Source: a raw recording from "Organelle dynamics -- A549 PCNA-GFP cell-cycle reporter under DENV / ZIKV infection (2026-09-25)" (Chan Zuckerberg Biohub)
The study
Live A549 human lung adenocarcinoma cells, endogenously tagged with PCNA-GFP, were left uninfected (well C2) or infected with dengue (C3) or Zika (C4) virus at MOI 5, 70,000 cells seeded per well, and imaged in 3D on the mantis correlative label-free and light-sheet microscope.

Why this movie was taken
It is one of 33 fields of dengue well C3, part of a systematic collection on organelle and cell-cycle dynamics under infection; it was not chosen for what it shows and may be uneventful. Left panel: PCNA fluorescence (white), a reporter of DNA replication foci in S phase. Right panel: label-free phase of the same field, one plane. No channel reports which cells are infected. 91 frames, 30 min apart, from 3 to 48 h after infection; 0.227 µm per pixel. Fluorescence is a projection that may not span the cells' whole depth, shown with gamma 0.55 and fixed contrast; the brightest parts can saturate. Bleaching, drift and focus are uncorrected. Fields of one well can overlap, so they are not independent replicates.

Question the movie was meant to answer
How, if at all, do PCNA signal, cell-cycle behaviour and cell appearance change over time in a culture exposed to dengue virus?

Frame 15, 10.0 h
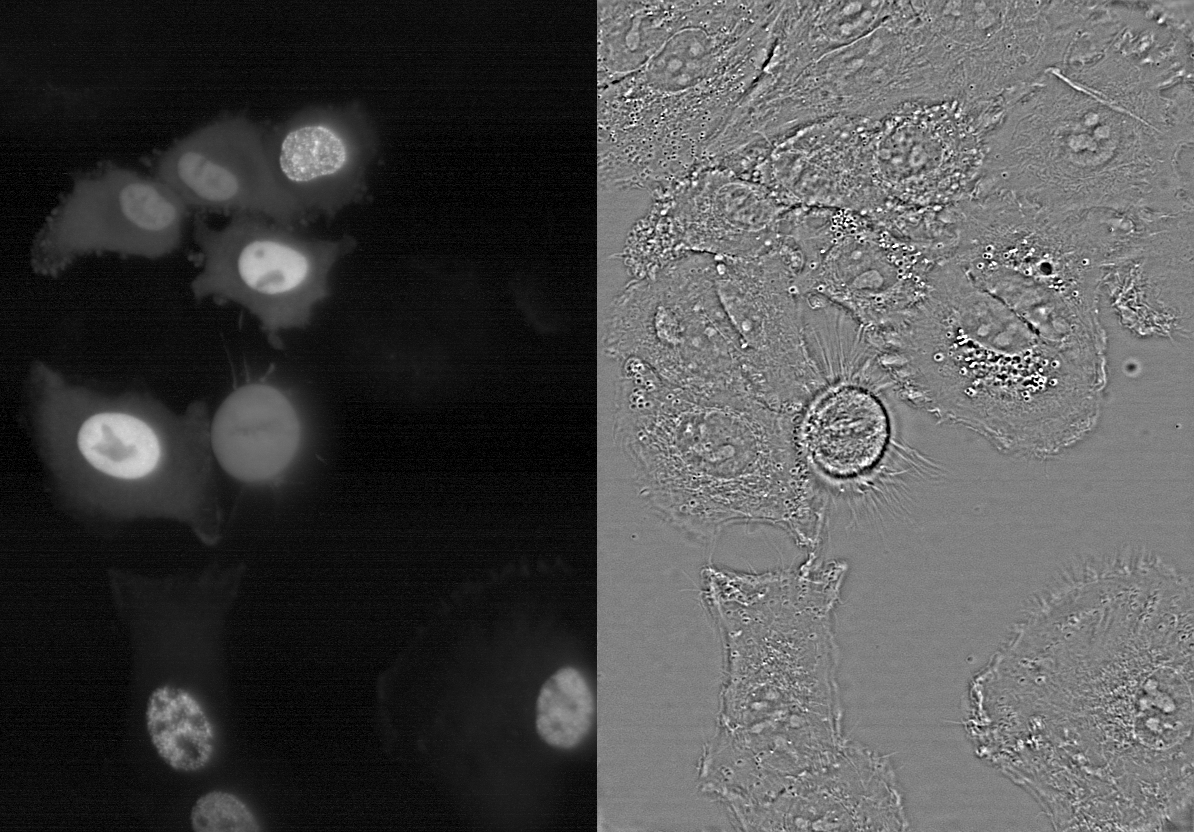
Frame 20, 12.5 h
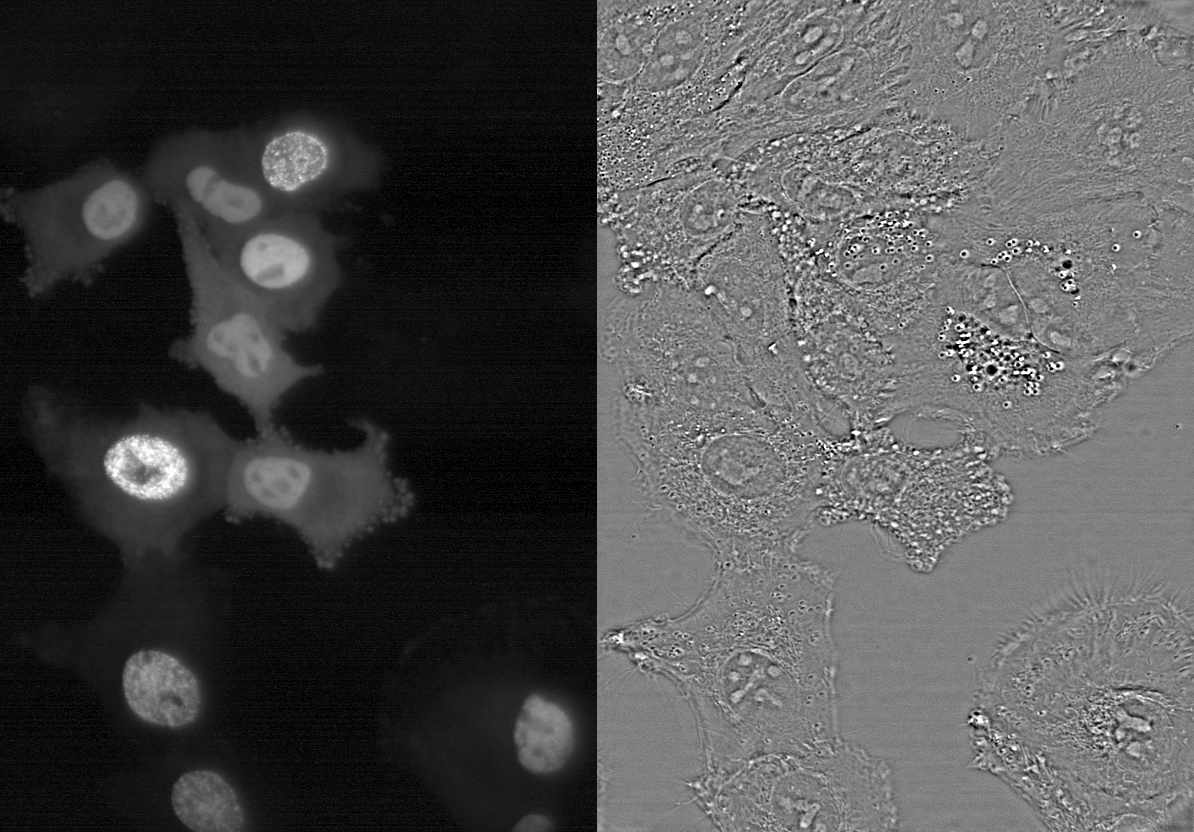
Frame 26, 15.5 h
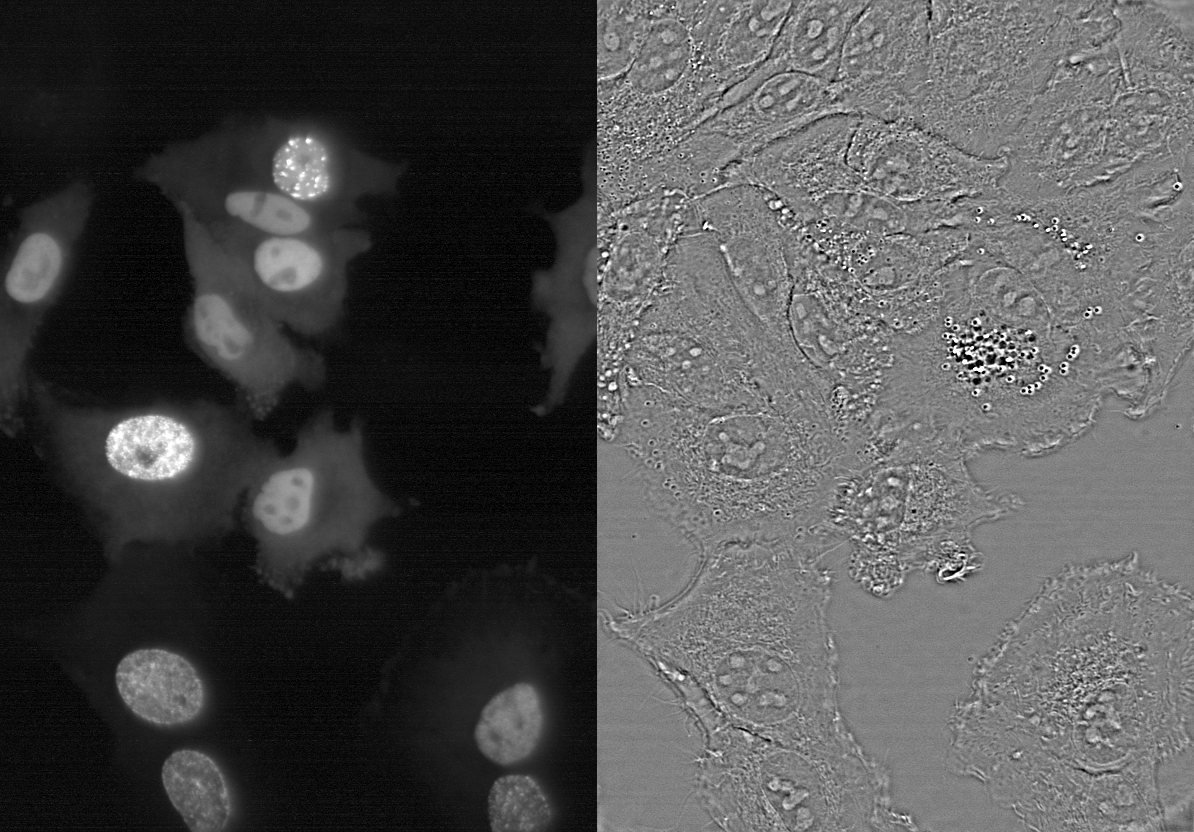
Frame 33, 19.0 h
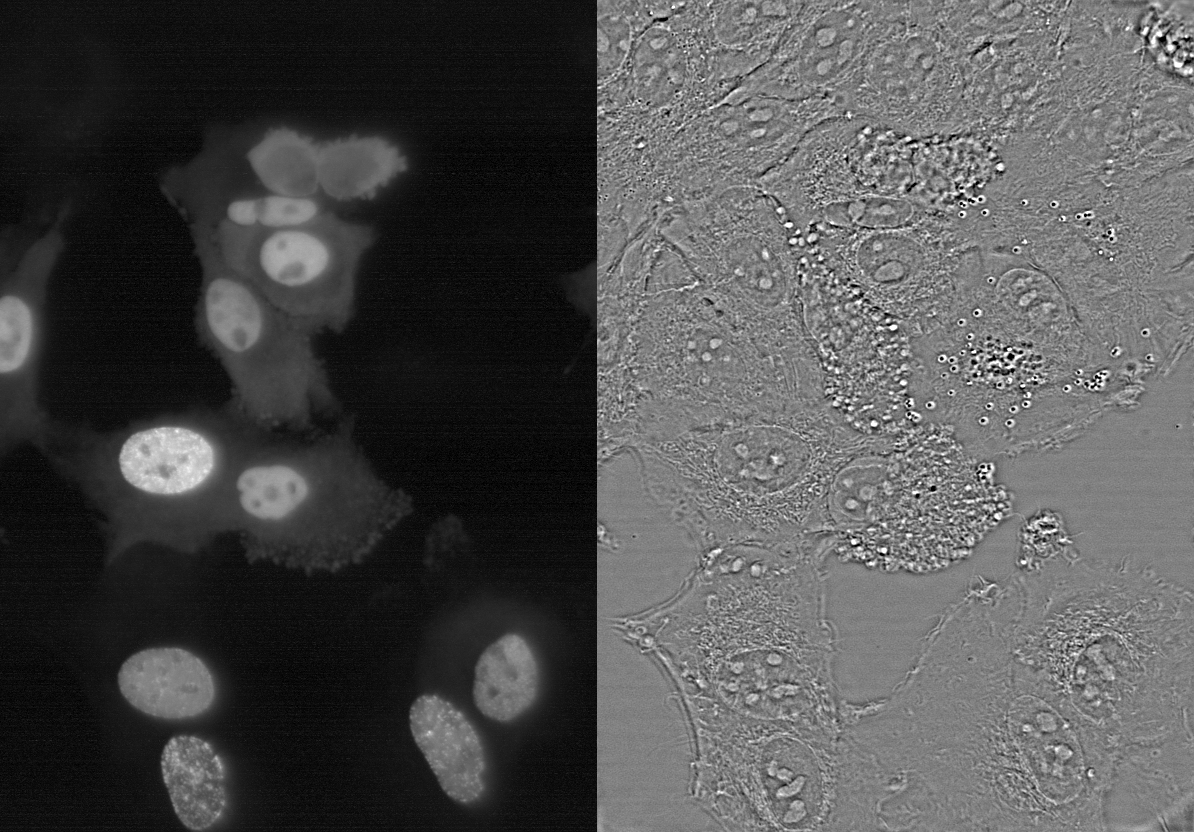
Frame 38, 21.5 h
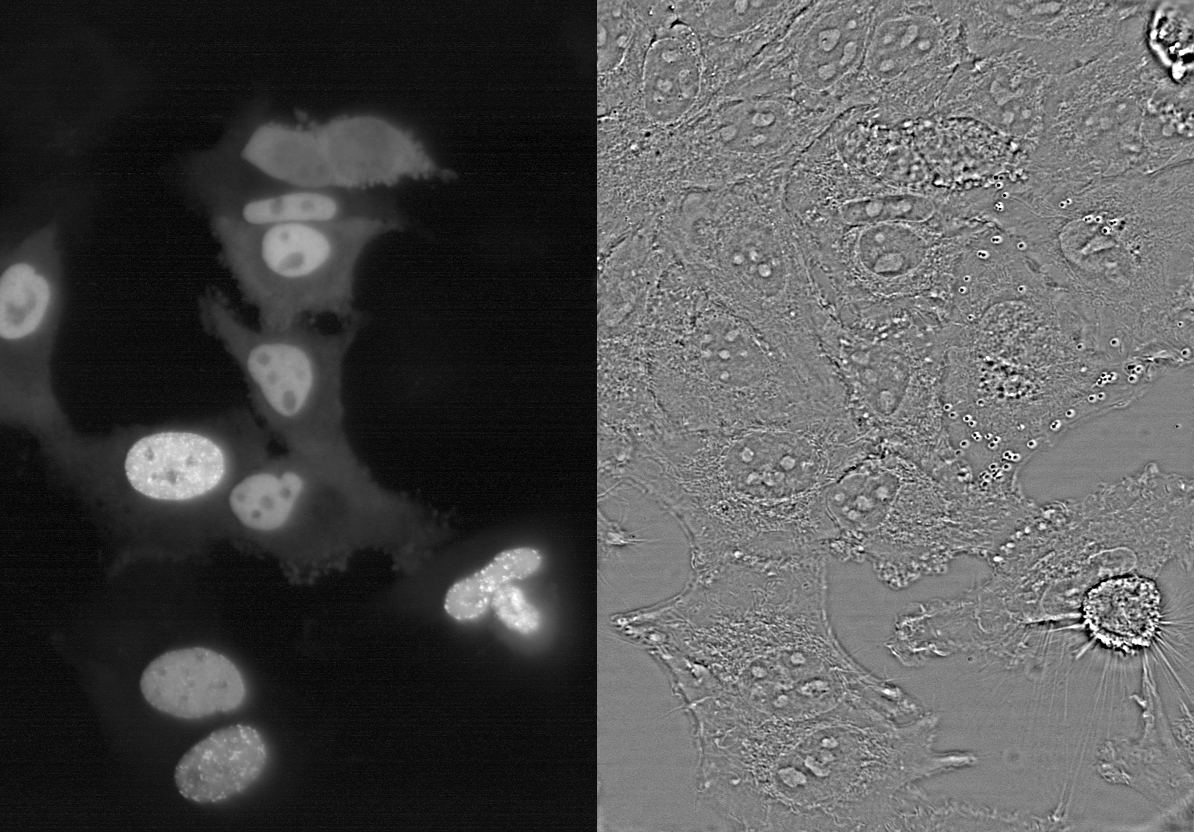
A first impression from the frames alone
The fate after S phase switches from prompt mitosis to no mitosis between about 16 and 25 h. Seen: tracked nuclei losing late S foci at about 7.5, 8 and 16 h divide within about two hours. Those losing foci at about 25.5 h (lower-right survivor), 27 h (lowest cell's neighbour), 34 h (lowest cell) and 35.5 h (left edge) are not seen to divide. The survivor stays smooth and flat for at least 22.5 h. The large spread cell, whose clear foci were gone by about 9 h, is an early exception. Inference: a time-locked G2 block or slippage out of G2 appears mid-experiment, as infection stress could produce. The numbers are small, and one cell leaves view.

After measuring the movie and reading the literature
Later in dengue culture, replicated cells rarely divide
In four fields of one dengue-exposed well, 11 of 12 lung cells that finished copying their DNA in the first 16 hours divided, but only 1 of 8 that finished later did, some dying first and some staying undivided; in two fields of one uninfected well, all 14 cells followed divided.

Untested first: no channel shows which cells are infected, there is no DNA-content or cyclin measurement, and each condition is one well. What follows is seen behaviour, not mechanism.

PCNA gathers into foci in S phase, turns smooth in G2 and spreads through the cell at mitosis, so a tagged cell can be followed from replication to division. The first reader proposed that this route closes in the dengue field between about 16 and 25 h.

The core is there. Three nuclei losing foci at 7.5, 8 and 16 h divided promptly. The lower-right survivor lost foci at 25.5 h and was still one flat nucleus at 48 h. The lowest cell lost most foci at about 25 h, not 34 h, and condensed at 43 h. Its neighbour lost foci at 19 h, regained fine ones at 23.5-25.5 h, and died undivided at about 31.5 h. The left-edge cell died too soon to count.

Over four dengue fields, 11 of 12 cells exiting S by 16 h divided, but only 1 of 8 exiting later. In two mock fields 14 of 14 divided within 5 h, 11 of them after 16 h. The contrast survives removing early deaths (1 of 5) and weakens when the two poorly defined exits also go (1 of 3).

Much speaks against a switch. Three of the seven late failures are deaths within 1-4 h. A tagged cell divided at 26.5 h and an untagged cell apparently at 42.5 h. A large spread cell may be an early failure. Clean long stalls are two cells, both in the main field. So mitosis becomes rare after late S exit in this well, partly through death and partly through stalling.

The projection could hide part of a rounded cell, but not two daughter nuclei for hours. Steady control nuclei argue against global focus change. Fates were chosen and read unblinded.

Foci faded and returned in four dengue tracks of 35, against 0 of 18 in mock. That difference is within chance, one such cell still divided, and local focus was not checked. It is a lead only, but it means smoothness alone is an unsafe mark of S exit.

The nearest paper opened, PMC3966871, found falls in cyclin B1, CDK2 and Aurora kinases in DENV-2-infected A549 cells at MOI 5 and 28 h, and inferred a G2/M or M-phase block. What remains new is the fate of individual cells. All 33 fields per well, replicate wells, DNA content and viral antigen staining would settle it.

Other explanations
1. Death pre-empts division, with no block. For: 3 of 8 late cases die within 1-4 h; D dies in S. Against: F and G live 18-22 h undivided, E and one 0139 cell longer than mock. As sole cause 0.25; as a large contributor 0.8.
2. Stalled or unfinished S phase read as S exit. For: foci fade and return in E, G and cells of 0139, 0120, 0002; G keeps rim dots. Against: F smooth for 22.5 h. For some cells 0.4.
3. Slippage into a tetraploid G1. For: F's large smooth nucleus. Against: nothing tested; no DNA or cyclin reporter. 0.25.
4. Well, density or light effect. For: one well per condition; E, F, G lose foci and D dies within about 1-2 h of each other, unexplained. Against: mock cells under the same imaging divide to the end. 0.15.
5. Projection, focus, bleaching or display. The projection may miss depth, so a rounded cell could be dimmed, and saturation affects bright D. Against: a division would leave two nuclei, mock mitoses are visible, and smooth nuclei keep a steady index. 0.05 for the missing mitoses; perhaps 0.15 for the shorter focus dips, since local depth changes were not tested.
6. Chance and selection: cases were picked by index and eye, unblinded. 0.1.

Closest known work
Nearest: PMC3966871 (opened), DENV-2 in A549 at MOI 5, 28 h proteome. CDK2, CDK4, cyclin B1 and Aurora A/B fall, and the authors say this points to a block in G2/M or in progression or exit from M. Same cell line and MOI, dengue (serotype not stated in our record), overlapping time. Differs: population proteins, no tracked fates. Left as new here: single-cell timing and fate after S exit, in few cells.
PMC9093132 (opened): Zika in neural progenitors causes unscheduled mitotic entry; different cells and virus, opposite direction.
PMC12316910 (opened): G2 DNA damage makes RPE1 cells bypass mitosis into tetraploid G1; a possible end state, no virus.
PMC3899331 (opened): live Fucci imaging of HIV Vpr G2 arrest; same kind of analysis, another virus.
PMC5464964 (abstract only): endogenous PCNA reporter; method.

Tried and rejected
- Automatic lineage tracking: tracks swap between touching nuclei, so fates were read by eye, unblinded.
- Dip hits in T81 (0139) are a track swap, and T24 (0120) changes cell after the dip; both discarded.
- Global focus or shift as the cause of smoothing at f45-46: not supported by control nuclei or phase registration, but the coincidence with D's death is unexplained.
- The left-edge and large spread cells, one 0139 cell (exit somewhere in f26-36, undivided until it left view) and one 0002 cell (uncertain S phase, undivided) were left out of the main count; the sensitivity test includes the last three.
- Edge cells and one mock cell exiting at f90 were excluded as unreadable or censored.

